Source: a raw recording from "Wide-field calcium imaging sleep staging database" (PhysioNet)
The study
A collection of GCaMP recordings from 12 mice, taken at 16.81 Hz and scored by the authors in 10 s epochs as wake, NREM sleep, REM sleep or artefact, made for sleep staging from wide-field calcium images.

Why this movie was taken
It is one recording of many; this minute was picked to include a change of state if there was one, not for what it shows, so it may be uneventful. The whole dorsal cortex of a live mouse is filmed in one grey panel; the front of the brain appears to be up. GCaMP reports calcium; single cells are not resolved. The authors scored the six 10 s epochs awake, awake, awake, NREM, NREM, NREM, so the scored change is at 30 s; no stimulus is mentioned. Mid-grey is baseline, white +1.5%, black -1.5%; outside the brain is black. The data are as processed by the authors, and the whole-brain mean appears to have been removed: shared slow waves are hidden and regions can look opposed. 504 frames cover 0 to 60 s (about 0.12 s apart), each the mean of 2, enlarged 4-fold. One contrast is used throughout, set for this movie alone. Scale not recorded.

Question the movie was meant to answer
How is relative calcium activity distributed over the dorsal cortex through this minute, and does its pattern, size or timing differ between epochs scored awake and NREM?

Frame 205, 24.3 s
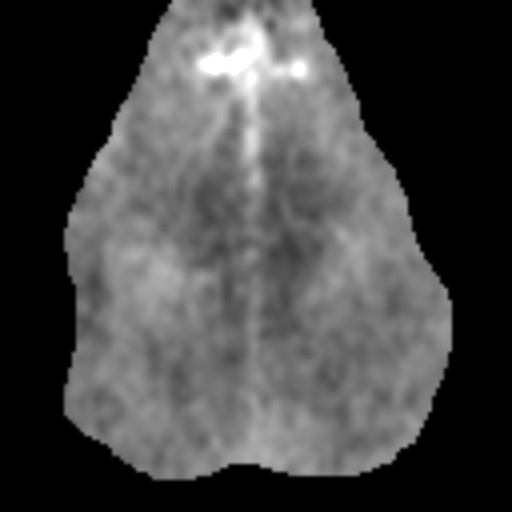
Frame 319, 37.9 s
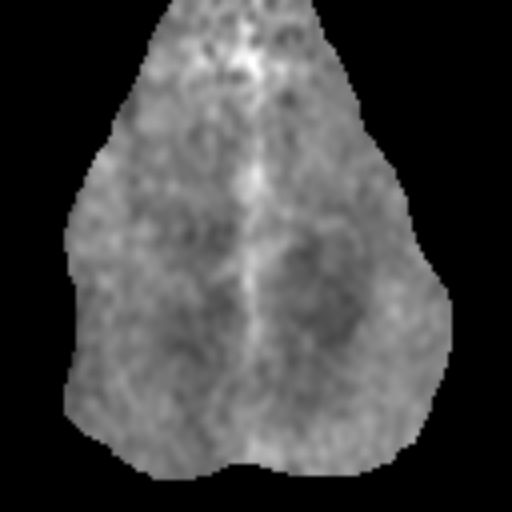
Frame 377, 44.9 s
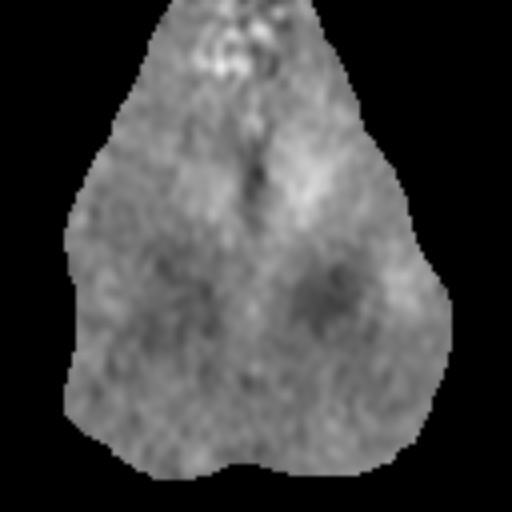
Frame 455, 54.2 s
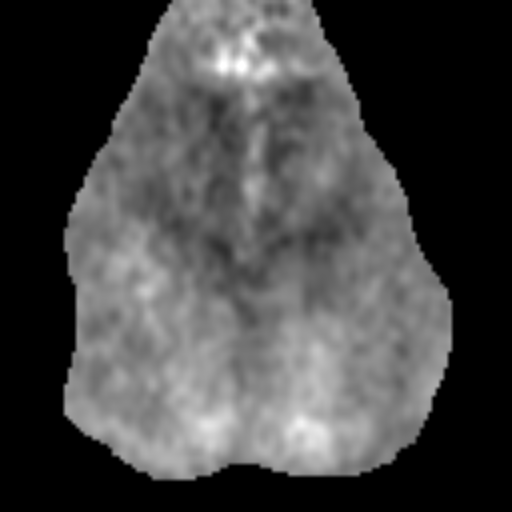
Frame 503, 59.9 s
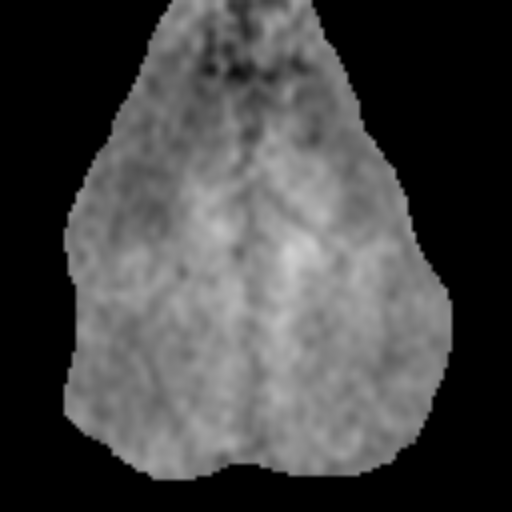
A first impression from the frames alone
A possible second, weaker posterior-to-parietal sequence near 39 s precedes the 53 s burst. At 39.2 s posterior cortex is raised on both sides while two mirror-image oblique bars of parietal/medial somatosensory cortex are low. The notes place a parietal rise at 39.8 s, about 0.6 s later. That is the order and approximate delay of the main burst (visual 52.7 to 52.9 s, parietal 53.3 s), where frontal-motor cortex was also low. The notes treated the forward movement as a single example. Two events would fit slow waves that tend to start in posterior cortex (inference), but the first is weak and its parietal phase is one-sided.

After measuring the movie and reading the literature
Weak posterior flicker at 39 s, no clear wave
In one mouse scored as asleep, the back of the cortex brightened weakly and a patch in front of it brightened about half a second later, but frontal cortex brightened as well, unlike the later large event, so this one event cannot be counted as a second example of it.

The first reader proposed that a weak rise of visual cortex at 39.2 s, then of parietal cortex, was a smaller instance of the burst at 53 s. This rests on one event in one movie.

First, what came out against the claim. Between the two phases at 39 s both frontal-motor areas brighten (+0.42); in the burst they are dark (-0.54). Of 22 NREM visual peaks followed by parietal ones in six movies, this has the highest motor signal. The burst used as a template scores 0.38 there, and 8.5% of windows score higher. The left parietal area barely moves (+0.11 against +0.53 on the right), and regressing out the vessels cuts the right to about 1 SD, whereas the burst survives. Parietal peaks fall near venous-sinus minima in 9 of 11 cases, in both states.

What favours it: both visual areas do rise (2.5 SD), the delay matches (0.4-0.7 s against 0.5-0.6 s), the visual map is the best match of 430 windows (r = 0.78), and local flow is unusually forward. One clear burst like that at 53 s, but not like that at 39 s, recurs in NREM in Ms6_fc6 (frames 379-385). The 53 s burst is thus probably a recurring pattern in this mouse, although parietal cortex is also high just before its first visual peak.

Is the forward order typical of NREM? Evidence is mixed. NREM visual peaks were followed by parietal in 22 and preceded in 12 of 37 (wake 5 and 4 of 12), but the window was chosen after seeing delays, 11 of 12 variants without the main movie were not significant, and the states did not differ (p 0.33). Flow was relatively more forward in NREM in 5 of 5 movies (p 0.015) yet not mostly forward in 4 of 5. Cross-correlation in Ms6 NREM gave no direction (p 0.60), with a control showing that a steady lead would be found.

Removal of the brain mean could have changed the frontal sign in either event or hidden a shared wave. The two-frame mean could not make a half-second delay. The minute was selected for a state change and is short.

The nearest paper opened is PMC5401891, with posterior-to-anterior motifs under anaesthesia; PMC9653484 describes occipital-high, sensorimotor-low patterns in natural NREM. The record reports nothing on this, and the source paper was not found.

Seen: two weak rises in order. Untested: any link or cause between them. The best reading is fluctuations that happened to line up (about 60%).

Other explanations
(1) Weak but true second instance of the 53 s sequence: about 15%. For: visual map, delay, forward flow; the type recurs in Ms6_fc6. Against: motor cortex high not low, template rank, left parietal nearly flat. (2) Visual-to-motor travelling wave, motor 0.24 s after visual: about 12%. For: visual at frame 330, motor at 332. Against: across movies motor peaks do not follow visual peaks above chance (NREM 12 of 37, chance 0.37; precede 19 of 37). (3) Blood signal or motion residual accounts for the parietal phase and mean removal for the rest: about 13%. For: sinus at -1.40 in frame 336, vessels explain 50-59% of parietal variance. Against: the brief symmetric visual rise largely survives regression. Removal of the brain mean can make regions look opposed, and can hide a shared wave; it could have produced or altered the apparent frontal sign in either event. Averaging two frames cannot create a 0.5 s delay but limits timing to about 0.12 s.

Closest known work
PMC5401891 (opened passages), nearest: GEVI voltage imaging from deep anaesthesia to awakening; three motifs, one from visual and secondary motor to primary motor cortex, posteroanterior, commoner toward awakening in 5 of 6 animals. Same: posterior start, mouse dorsal cortex. Differs: anaesthesia, voltage, thousands of events, no natural NREM and no visual-to-parietal delay in the passages read. PMC9653484 (opened passages): cortex-wide calcium imaging in natural sleep; NREM alternates between an occipital-high, sensorimotor-low pattern and its opposite. Same: the 53 s map. Differs: patterns, not delay, in the passages read. PMC7189682 (opened passages): GCaMP6f under ketamine; waves mostly start in prefrontal cortex, with a retrosplenial spot in one of two mice. PMC5648115: seen in search, not opened. Left as new: only an unproven NREM bias of visual before parietal.

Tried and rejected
Cross-correlation: Ms6 wake, parietal leads (asymmetry -2.49, p<0.01, 90 s); Ms6 NREM, no direction (-0.32, p 0.60, 120 s); main NREM visual lead +1.49, p 0.09; Ms4 and Ms3 lean to visual lead in all 4 state groups (+0.66 to +1.51), none significant. Positive control: an injected constant 5-frame lead at a quarter of parietal amplitude was detected in 79 of 100 runs, so a steady lead would show, but occasional sequences might not. Template against its time reversal: similar best scores in Ms6 movies; in Ms6_fc6 forward is higher (0.73 v 0.66) at the event of; outside the burst the main movie's two best forward matches are in wake (0.71, 0.67). Single-mouse counts: Ms4 NREM 6 v 2, p 0.04; Ms3 wake 4 v 1, p 0.045; Ms6 other three NREM 11 v 9, p 0.28. Threshold 1.5 SD without the main movie kept p 0.035. Flow in absolute terms: high-amplitude frames forward in 39-52% of NREM and 21-40% of wake in movies with both states. Native 16.81 Hz data were not available. Many tests were run without correction.

